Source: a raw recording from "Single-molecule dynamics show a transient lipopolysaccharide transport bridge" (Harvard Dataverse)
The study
The authors label one subunit of the machine (LptA, B, C, D or E) and film single molecules in bacteria, inferred to be live Escherichia coli. By general knowledge, these proteins carry LPS from the inner to the outer membrane.

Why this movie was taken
It is one of several recordings, with and without arabinose, of cells carrying an arabinose-inducible LptC-LptA fusion; here induced (concentration unknown). Yellow to white: labelled LptB, the cytoplasmic ATPase of the inner-membrane complex (identity inferred from strain numbers; dye unknown). Blue: cell bodies from one inverted phase-contrast still taken about 19 s earlier, repeated in every frame and possibly offset, so it cannot show change. TIRF lights only the side of each cell next to the coverslip. 150 frames, 0.10 s apart, the first 15.2 s of a 41 s recording; no stimulus during filming. Spot-rich 30.7 µm crop, 0.080 µm per pixel, lightly smoothed, static background subtracted, fixed contrast (brightest objects saturate), no bleach or drift correction. Spots are diffraction-limited and can vanish by bleaching, blinking or leaving the lit zone; some may be dye on the glass. Brightness and spot counts cannot be compared between movies.

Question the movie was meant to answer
How do single LptB molecules behave when the LptC-LptA fusion is induced, compared with uninduced cells?

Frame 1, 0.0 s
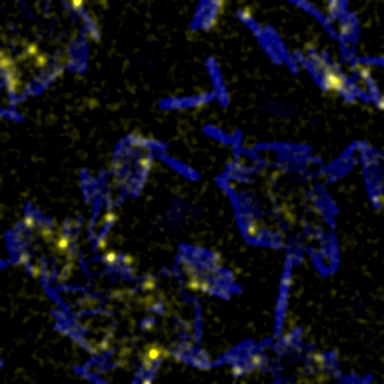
The cells are E. coli, whose outer membrane needs a steady supply of LPS. From other work, two copies of LptB sit on the cytoplasmic side of the inner membrane and hydrolyse ATP, driving LptF and LptG to extract LPS and push it onto periplasmic LptC. LptA carries it across the periplasm to LptD-LptE in the outer membrane. An LptB held in a complete bridge should be nearly immobile, because outer-membrane proteins barely diffuse, whereas LptB in an unbridged complex should wander through the inner membrane and free LptB should move faster still. Here the cells have been induced to make an LptC-LptA fusion, which might alter how bridges form or last; the movie asks whether LptB stays put or moves.

At the start, labelled LptB appears as scattered compact spots, mostly on or beside clustered cells, while many cell bodies show few or none. Fainter, patchy signal over some clusters could be LptB that is moving fast or out of focus, or cell autofluorescence. The sharp spots are compatible with slow or tethered LptB, but one frame cannot establish mobility. The brightest may hold several labelled molecules, and those off the cell outlines may be dye on the glass or reflect offset of the earlier cell image.

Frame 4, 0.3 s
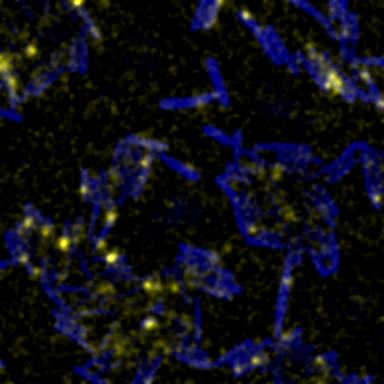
Two kinds of LptB behaviour begin to separate. Several molecules hold their place: the bright pair among the left-hand clustered cells, and the two spots at either end of the short rod above them, stay within about a spot width for 0.3 s. Free cytoplasmic LptB, at several µm²/s, would cover more than a micrometre in that time, so these are probably membrane-bound in the complex. The interval is too short to tell a completed bridge from a slowly wandering inner-membrane complex, and stuck dye is not excluded.

Other signals are brief. The spot beside the brighter of that pair is gone by 0.1 s, two on the compact central clump fade by 0.2 s, and one of the brightest, lower down, vanishes between 0.2 and 0.3 s. Another brightens nearby over the last two frames. Release into fast diffusion could explain the losses, but so could bleaching or blinking. The abrupt loss of a bright spot weakens my suggestion that the brightest hold several labels, at least there.

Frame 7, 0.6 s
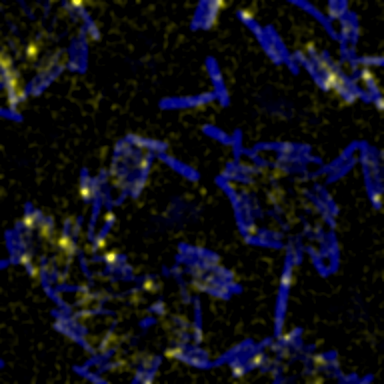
Several LptB molecules are now holding position long enough to count against free wandering in the inner membrane. The brighter of the left-hand pair and both spots on the short rod have stayed within roughly 0.1-0.2 µm since the start. An inner-membrane protein diffusing at about 0.1 µm²/s would typically cover about 0.5 µm in 0.6 s. Tethering through a bridge to the outer membrane would fit, but so would a very slow complex or dye stuck to the glass.

Other LptB signals remain transient. A bright spot lower in the cluster is strong at 0.4 s and gone at 0.5 s, an abrupt loss most simply read as bleaching or blinking, though release is possible. An elongated signal appears about 3 µm away at 0.6 s, too far to link to it confidently. In the elongated cell at the left edge, the signal redistributes along the cell between frames, which may reflect mobile LptB, but several overlapping molecules blinking would look similar.

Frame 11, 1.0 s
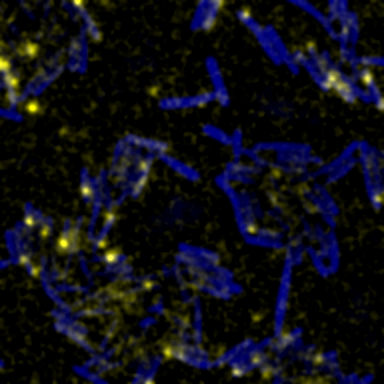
The longest-held LptB molecules have now stayed put for a full second. The bright left-hand spots and both spots on the short rod remain within roughly 0.2 µm, where wandering at 0.1 µm²/s would typically carry them about 0.6 µm. This strengthens the case for tethering, probably through a bridge to the outer membrane, although stuck dye would look the same. The rod's spots are dimmer at 1.0 s but have not moved, so dimming here need not mean release.

A bright spot appears at 0.8 s about 1 µm outside the nearest upper-left cell outline and stays there to 1.0 s. Dye or debris landing on the glass is the likeliest reading, and it shows that immobility alone does not prove bridging.

Other LptB signal is blurred: along one edge of the cell group above the short rod, a streak appears at 1.0 s, and hazy signal rises over the lower-left cells. Both could be mobile LptB, but overlapping or out-of-focus molecules fit too.

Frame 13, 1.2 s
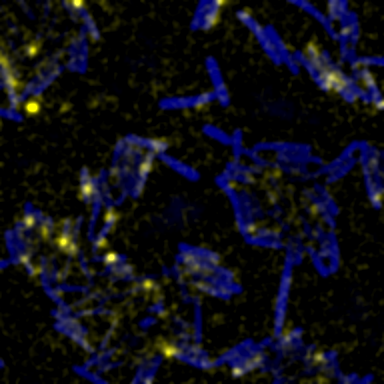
Mobile and held LptB now appear side by side. On a narrow cell in the upper-right cluster, a compact spot at 1.0 s gives way by 1.1 s to fainter signal drawn out along the cell, and at the left edge two spots merge into a streak by 1.2 s. LptB freed from the membrane complex altogether would blur along its cell like this within one exposure, whereas a whole complex released from a bridge, at about 0.1 µm²/s, would move only some 0.2 µm in 0.1 s and still look compact. Bleaching of a bright molecule over dimmer ones would look similar, so release is only a guess.

The bright left-hand spots and the short rod's two spots stay within about a spot width, still compatible with tethering. So does the off-cell spot, which still warns that stuck dye looks the same.

The lower-left haze breaks into patches at 1.1 s and is about a fifth weaker by 1.2 s. Since it spans several cell outlines, one LptB confined to a cell cannot explain it; several molecules, or drifting out-of-focus material, are likelier.

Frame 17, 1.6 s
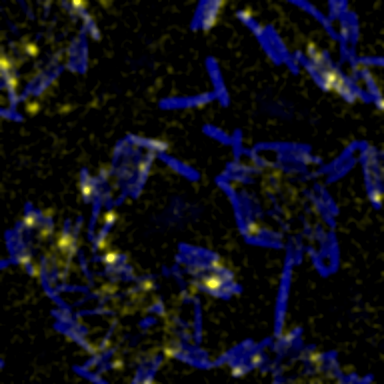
A mobile LptB may have been caught on the compact central clump. Signal there is faint and patchy to 1.4 s, gathers into a modest spot at 1.5 s and becomes a bright, compact one at 1.6 s. Capture into a bridge would concentrate its light this way, but so would a dark label switching on or a molecule entering the lit zone, so it must hold its place before capture is credible.

The bright off-cell spot, probably stuck dye, collapses to a dim remnant in the same place between 1.5 and 1.6 s. Bleaching or blinking partway through the exposure would do this, so sudden loss on a cell need not mean LptB release.

The short rod's spots still hold position, though the lower one dims and recovers. The left-edge streak resolves into two spots again and the lower-left haze recovers by 1.3 s, so neither change was lasting; both look like fluctuation from mobile or blinking molecules.

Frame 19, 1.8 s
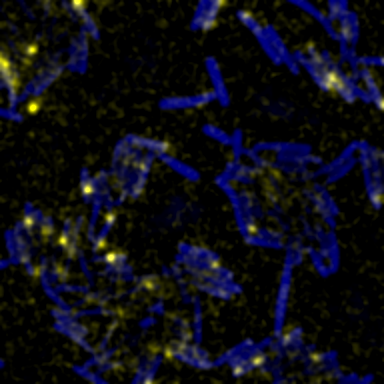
The candidate capture on the central clump fails the test of holding its place. Its bright signal at 1.6 s falls to a faint patch by 1.7 s and is gone at 1.8 s. A bridge that brief is not impossible, but a label blinking on and off, or LptB briefly passing through the lit zone, is likelier. A weaker spot on the same clump's edge persists.

The off-cell spot near the upper-left cells, dim at 1.6 s, is bright again in place at 1.7 and 1.8 s. That favours blinking over permanent bleaching, correcting my suggestion that either could explain its collapse.

The brighter left-hand LptB and the short rod's two remain in place, now for 1.8 s, though the rod's upper spot dims; this fits tethering but still cannot exclude stuck dye. At the left edge, two spots become a streak again, so LptB may be moving repeatedly along that cell, or several molecules may be blinking there.

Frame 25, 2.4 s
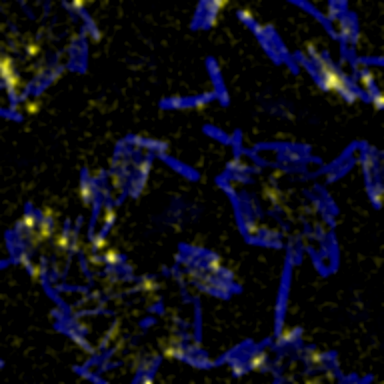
Most of the persistent LptB stays held, and one spot may be creeping. The brighter left-hand spots and the short rod's two have kept within about 0.2 µm for 2.4 s, where diffusion at 0.1 µm²/s would typically carry them about 1 µm. If each is one molecule, that implies only thousandths of a µm²/s. Bridging fits, but so does stuck dye. Because the rod's spots sit near its ends, LptB caught in polar aggregates is another possibility.

The spot on the small cell group just above the short rod behaves differently. From about 2.2 s it dims, and by 2.4 s its centre has shifted roughly 0.3 µm while its neighbours stay put, so stage drift cannot explain it. A weakly held LptB could move like this, but so could one of two overlapping labels going dark.

The off-cell spot dims again at 2.4 s, consistent with blinking. The lower-left haze strengthens around 2.1-2.3 s and subsides, which is only fluctuation.

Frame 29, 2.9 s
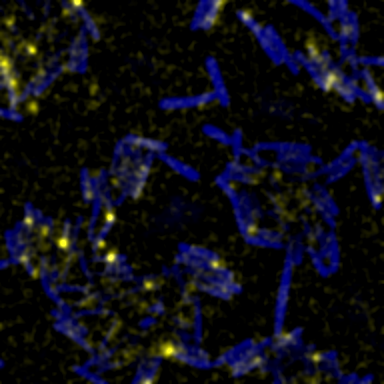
The longest-held LptB molecules remain confined, now for 2.9 s, while other labels around them disappear. The bright left-hand spots and both on the short rod keep their places. The rod's upper spot brightens by 2.8-2.9 s as its lower one weakens, neither moving, so label or illumination changes explain this better than LptB passing between the ends.

The possible creeping LptB above the rod is lost by 2.6 s, leaving only weak signal nearby. Its 0.3 µm shift was therefore too brief to count as slow diffusion; a label going dark beside a dimmer one is at least as likely. Along the bottom edge, one of two neighbouring LptB spots fades from about 2.2 s and is nearly gone by 2.6 s, without a visible track. The brighter one only dims, to about half at 2.9 s, and is still at its site, so that is flicker rather than release.

At the left end of that lower cell group, a persistent spot brightens unevenly and broadens by 2.9 s. A second LptB joining it is possible, but another label switching on, or movement toward the glass, would look similar.

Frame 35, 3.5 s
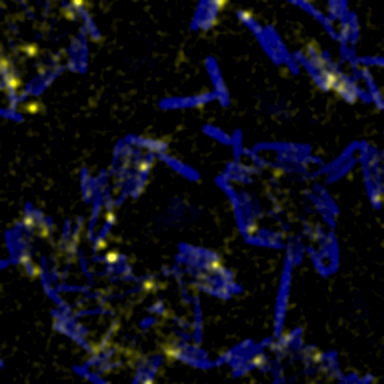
One of the longest-held LptB molecules is lost in this interval. The bright left-hand spot among the narrow cells keeps its place to 3.1 s, is under half as bright at 3.2 s and gone by 3.3 s, with no sideways step first. So abrupt a loss suggests a single label bleaching or blinking, or LptB leaving a bridge and blurring away. Faint streaks along the neighbouring cells were already there before the loss, so they do not show that it was released. Its visible hold of at least 3.1 s is therefore only a minimum for tethering. Its partner below the short rod and the rod's own two spots remain fixed.

On the cell group above the rod, a spot brightens and sharpens from about 3.1 s and holds to 3.5 s. It is a capture candidate, but not a clean one: dimmer LptB signal has lain within about 0.4 µm of this place since 0.0 s, so a label switching on beside one already there fits at least as well.

The lower-group spot that broadened at 2.9 s fluctuates and is diffuse by 3.5 s, which weakens the idea that a second LptB joined it stably.

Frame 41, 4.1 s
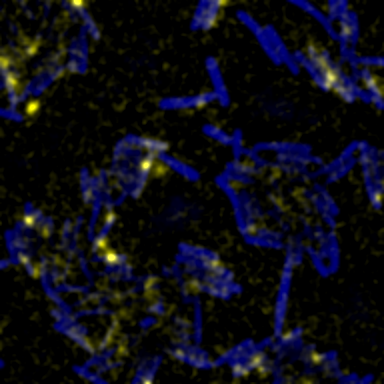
The LptB spot on the cell group above the short rod remains a capture candidate: it has stayed compact and within about 0.2 µm for roughly a second since it brightened, and is still gaining brightness at 4.1 s. A bridge holding that LptB would fit, but dimmer signal was there before it, and rising brightness suggests a further label switching on or moving toward the glass. A dimmer signal appears beside it only at 4.1 s, too late to interpret. The bright spot below the rod has now held for 4.1 s, as have the rod's own two despite their flicker.

Other LptB is lost in different ways. At the tip of the long upper cell, a spot persists to 3.8 s and is gone at 3.9 s, compatible with a single label bleaching or with release. East of the lower-left cells, another dims in place from 3.6 s and is diffuse by 4.1 s, which suggests a slow change of focus or several labels. The lower-group spot I called diffuse at 3.5 s re-brightened in place at 3.6-3.7 s before fading, so its earlier broadening was a fluctuation, not departure.

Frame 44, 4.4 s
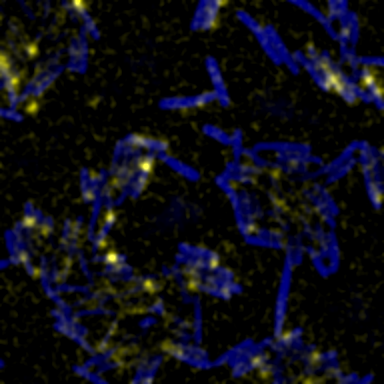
An LptB signal on the east side of the lower-left cells that seemed to be fading turns out not to have been lost. It is diffuse at 4.1 s, becomes compact in nearly the same place by 4.2 s and stays there to 4.4 s. This weakens my earlier reading of a slow focus change: LptB slowing after local movement would sharpen like this, but so would one label switching on among dimmer ones.

The capture candidate above the short rod stays bright, but its centre has shifted by about 0.3 µm since it brightened, while the rod's spots have moved less than 0.05 µm. A molecule fixed by a complete bridge should not do that; a slowly moving LptB, or a brighter label switching on beside a dimmer one, would. Its faint neighbour is gone by 4.3 s, too brief to be a held LptB. The bright spot below the rod and the rod's own two hold, though the rod's lower spot dims in place.

In the upper-right cluster, LptB signal drawn out along one cell blurs at 4.3 s and sharpens again at 4.4 s, compatible with mobile LptB or several blinking labels.

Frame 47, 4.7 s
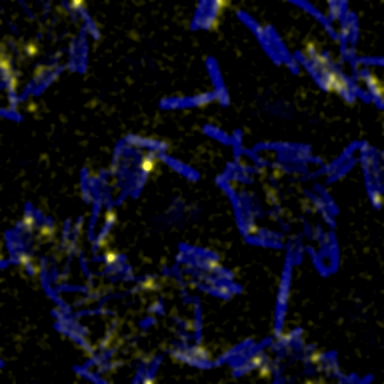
Little changes in the held population, but the capture candidate above the short rod looks less like one tethered LptB. Since it brightened at 3.1-3.3 s its centre has shifted by about 0.35 µm and its light has grown by roughly half, both gradually. Slow wandering of one LptB explains the shift but not the added light, which a second label appearing beside a dimmer one, or movement toward the glass, would supply. The bright spot below the rod and the rod's upper spot have held for 4.7 s; the lower one recovers at 4.6 s, then weakens again, so its dimming was flicker.

Among the left-hand cells, a second LptB signal looks sharper beside a steadier spot by 4.6-4.7 s. It has been at that site since the start, so this is flicker of confined LptB rather than a new capture. The spot on the east side of the lower-left cells stays put through 4.6 s but blurs slightly at 4.7 s.

In the upper-right cluster, signal alternates between compact and drawn-out along two neighbouring cells. LptB shuttling between slow and mobile states could do this, but several blinking molecules explain it as well.

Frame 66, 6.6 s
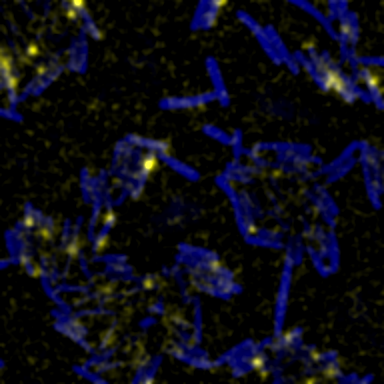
One of the longest-held LptB molecules disappears: the brightest spot just below the short rod keeps its place at full brightness to 6.1 s and is gone at 6.2 s, within one frame. Its neighbours on the rod remain, so stage drift or a general focus loss is unlikely. Free wandering at 0.1 µm²/s would typically have carried it about 1.5 µm in those 6 s, so it was tethered or stuck. Its end leaves no visible track, and a label bleaching is as likely as LptB leaving a bridge; the hold is only a minimum.

The candidate above the rod settles after moving. Its centre travels about 0.5 µm between 3.3 and 5.8 s, but from 5.3 to 6.6 s it stays within about 0.1 µm. LptB wandering and then being held would look like this, as would a brighter label taking over from a dimmer one beside it. The LptB east of the lower-left cells also holds. Beside the west flank of the compact central clump, another spot strengthens by 5.3 s, spreads sideways at 5.7 s and is gone at 6.0 s. LptB briefly held and then moving could look like this, but so could overlapping labels blinking.

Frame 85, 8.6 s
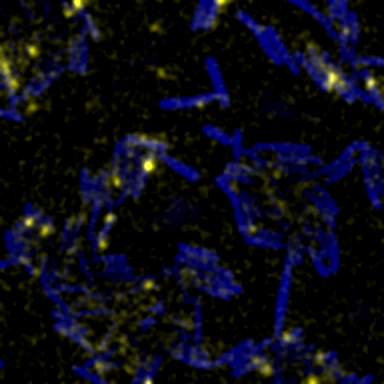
The held LptB stays held. The short rod's two molecules have kept their places for 8.6 s, scattering by only about 0.03-0.04 µm in each direction with no growth over seconds, while wandering at 0.1 µm²/s would typically cover about 1.9 µm. Long-lived bridges would explain this, but so would stuck label or polar aggregates. The candidate above the rod has also stayed within about 0.1 µm since 5.3 s, after its earlier shift.

A new LptB signal builds up gradually at the meeting point of the lower-left cells, from nothing at 7.4 s to more than twice its surroundings at 8.6 s. A single label switching on would jump in one frame, so several LptB gathering, or a structure moving toward the glass, fits better.

Among the left-hand cells, the second LptB signal flickers beside its steadier neighbour but never goes dark. The upper-right signal likewise spreads along its cell at 7.5 s and is compact at the original site again by 8.0 s.

In the lower cell group, a bright LptB spot weakens from about 7.6 s, and a stronger one builds about 1 µm away by 8.6 s. The first is still visible beside it, so these are separate labels rather than one hop. Two spots appearing away from any cell after 7.2 s are probably dye on the glass.

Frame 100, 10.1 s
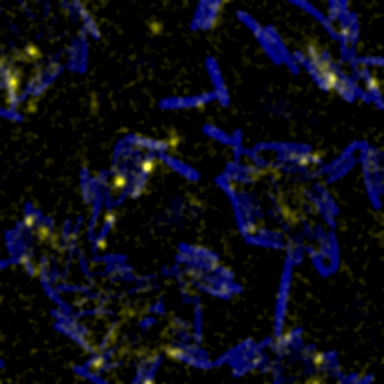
The LptB signal above the short rod is probably more than one label. At 9.4 s it drops to about a third of its brightness and its centre steps back 0.2-0.3 µm, toward where the dimmer signal lay before 3 s; by 9.8 s both brightness and position are restored. A bright label blinking off and exposing a dimmer neighbour explains the fall and the step together. If so, its earlier shift need not have been movement, and its first brightening was probably a label switching on rather than a capture.

A second LptB on that cell group vanishes by 8.8 s, reappears faintly at 9.4 s within about 0.3 µm, and is bright from 9.6 s. A blinking label or new arrival could explain it. The rod's two molecules have held for 10.1 s despite flicker, compatible with bridges, polar aggregates or stuck label. The signal where the lower-left cells meet keeps growing steadily, which favours gathering LptB or approach to the glass over one label switching on.

Elsewhere, spots at the upper-left cells and east of the lower-left group disappear by 9.4 s without a visible track, so bleaching and release remain unresolved. Paired signals on the upper edge of the large right-hand group are too recent to interpret.

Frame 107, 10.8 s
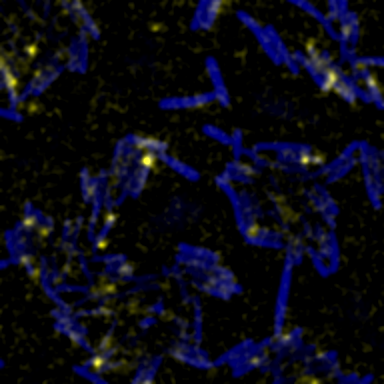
The capture candidate above the short rod now moves while remaining compact. Of the two bright spots there it is the farther from the rod, and it creeps steadily away, roughly 0.4 µm from 10.4 to 10.8 s, while the rod's own two stay put, which argues against stage drift. A complete bridge to the outer membrane should not travel this fast. If this is one molecule, a single step of that size suggests roughly 0.1 µm²/s, compatible with an unbridged inner-membrane complex, though one short track gives only an order of magnitude. Overlapping labels changing brightness could also shift the centre, as they may have done here before. Either way, this spot can no longer be read as LptB held in one bridge since about 3 s, and a compact spot need not be bridged LptB.

The other bright LptB, nearer the rod, holds its place to 10.4 s and is gone by 10.6 s without a track, so bleaching, blinking and release all remain possible. The rod's two have now held for 10.8 s. The signal at the junction of the lower-left cells has stopped climbing so steeply and stays compact.

On the upper edge of the large right-hand group, the paired signals dim and return in place, favouring flicker of confined labels over movement.

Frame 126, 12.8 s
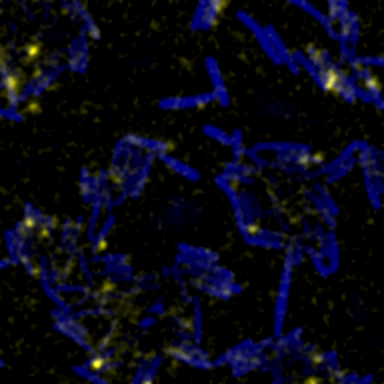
One of the two longest-held LptB molecules on the short rod, at its upper end, is lost. It keeps its place to 12.3 s, a little dimmer in its last frame, and is gone at 12.4 s, whereas wandering at 0.1 µm²/s would typically have carried it about 2.2 µm. Its partner at the other end stays put, so a focus change is unlikely. Bleaching, a long dark state or release from a bridge could each end the signal, so the hold is a minimum.

From 11.2 to 11.4 s a second bright spot stands about 1 µm beside it, absent at 11.1 and 11.5 s. It keeps one place for its three frames, so a label blinking on, or LptB pausing briefly in the lit zone, fits better than one passing through.

The creeping LptB above the rod vanishes at 11.0 s, so its apparent diffusion remains one short track. Two spots on the far-left cells, there since the start, and the newer spot where the lower-left cells meet stay fixed, while the paired signals on the large right-hand group keep flickering in place, supporting confinement without identifying its cause.

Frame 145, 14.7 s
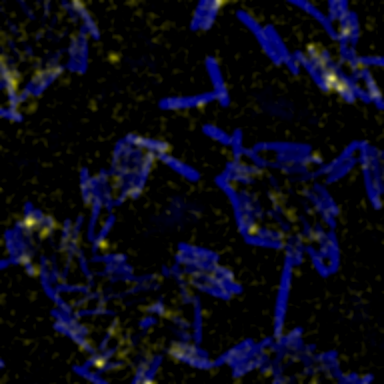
The held LptB population thins further, again without visible departures. In the upper-left cluster, a bright LptB that has kept its place from the start is still there at 14.1 s and gone at 14.2 s, while the two bright spots near the lower end of the lower-right cells fade between about 14.0 and 14.6 s. Bleaching, dark states or release could each explain these losses. LptB at the short rod's lower end and the two spots on the far-left cells are still in place after 14.7 s, when wandering at 0.1 µm²/s would typically have taken each about 2.4 µm. Tethering remains plausible, but so do a polar aggregate and stuck dye.

On the cell along the top of the group above the rod, signal brightens at 13.1-13.4 s and then spreads along it, compatible with mobile LptB or several blinking labels.

A bright spot about 1.5 µm from any outline is present only from 14.0 to 14.2 s, probably dye briefly at the glass. It lasts three frames, just like the brief spot beside the rod at 11.2-11.4 s, so that one may have been dye too.

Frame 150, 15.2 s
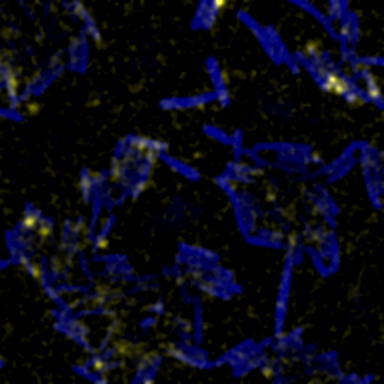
A fast-moving LptB may be running along a thin cell among the lower-left cells. Its signal fills roughly 2.5 µm of the cell at 14.8 s, gathers into a compact spot toward one end at 14.9 s, then stretches back the other way by 15.1 s and is faint at 15.2 s. One molecule shifting about 1.5 µm in 0.2 s would imply several µm²/s, closer to free cytoplasmic LptB than to a membrane complex. But this cell has carried drawn-out, fluctuating signal throughout, about five times the level over bare glass, so several LptB molecules moving or blinking, over some autofluorescence, explain it at least as well.

The held LptB nearby has not moved. The short rod's lower spot and the two spots on the far-left cells have kept their places for 15.2 s, and the newer spot where the lower-left cells meet also remains. On the large right-hand group, a spot near the lower edge that had held from the start is gone by 14.8 s without a track.

Induced cells thus show confined and apparently mobile LptB together. Whether the fusion shifts that balance needs the uninduced recording, and bleaching, blinking and stuck dye still limit reading these holds as bridge lifetimes.

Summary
LptB is the ATPase that powers LPS extraction from the inner membrane of *E. coli*. From other work, LptC and LptA link its complex to LptD-LptE in the outer membrane, whose proteins barely diffuse [PMC11912417], so bridged LptB should hardly move, while unbridged LptB should wander; the inner-membrane protein TatA, for example, diffuses at about 0.13 µm²/s [PMC4276291]. In these induced cells, confined and apparently mobile signals coexist throughout. LptB at the short rod's lower end and at two sites on the far-left cells keeps its place for all 15.2 s, scattering by only about 0.03-0.05 µm with little or no growth over seconds. Others hold just as tightly and then vanish without a track: a left-hand spot at 3.2 s, its brighter partner below the rod after 6.1 s, the rod's upper end after 12.3 s and one in the upper-left cluster after 14.1 s. The bright signal above the rod behaves differently: its centre shifts about 0.5 µm between 3.3 and 5.8 s, steps back when it dims at 9.4 s, creeps about 0.4 µm more from 10.4 s and is gone at 11.0 s, so it is slow LptB or several labels, not one fixed bridge. Signal repeatedly spreads along several cells, and one may run along a thin cell at 14.8-15.2 s. Fewer bright spots remain by the end, probably largely through bleaching.

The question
This movie answers the question partly. It describes the induced state: some LptB is confined for seconds to at least 15 s, far longer than free membrane diffusion would allow, while other LptB appears mobile. The 0.0, 4.1, 8.6 and 15.2 s frames show the holds best; 10.4-10.9 s and 14.8-15.2 s give the best, but ambiguous, evidence of movement. Confinement fits bridging, but polar aggregates and stuck dye remain possible, and bleaching makes hold times minimum values. Confinement without a bridge also occurs: inner-membrane TonB stays within about 0.27 µm [PMC5147803], though the spots held here are tighter. Two uninduced recordings of the same kind also contain spots that keep their place to the end, so long holds are not peculiar to induced cells. The movie cannot show whether the fusion stabilises, weakens or leaves bridges unchanged. That needs tracked molecules from many induced and uninduced cells, with matched bleaching controls.

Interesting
1. Where the lower-left cells meet, LptB signal climbs gradually from 7.5 to about 10.5 s and then stays. One label switching on would jump, so LptB may be gathering there, or a cell or debris may be settling toward the glass. Confidence in the gradual rise is high, in its cause low. Simultaneous cell images and a second, unrelated membrane label would separate these.

2. Several lasting spots sit at or near cell ends, including both on the short rod. LptB complexes might be retained at poles, or misfolded protein might collect there. Confidence is low, because the cell image is older and possibly offset. Mapping positions against simultaneous outlines, with an aggregate marker, would help.

3. Neighbouring cells differ: some carry held spots, some drawn-out signal, and some almost none. Uneven fusion induction, known for arabinose promoters at subsaturating doses, could contribute, as could labelling or contact with the glass. The differences are clear, but their cause is a guess. Measuring fusion level and LptB mobility in the same cells would test this.

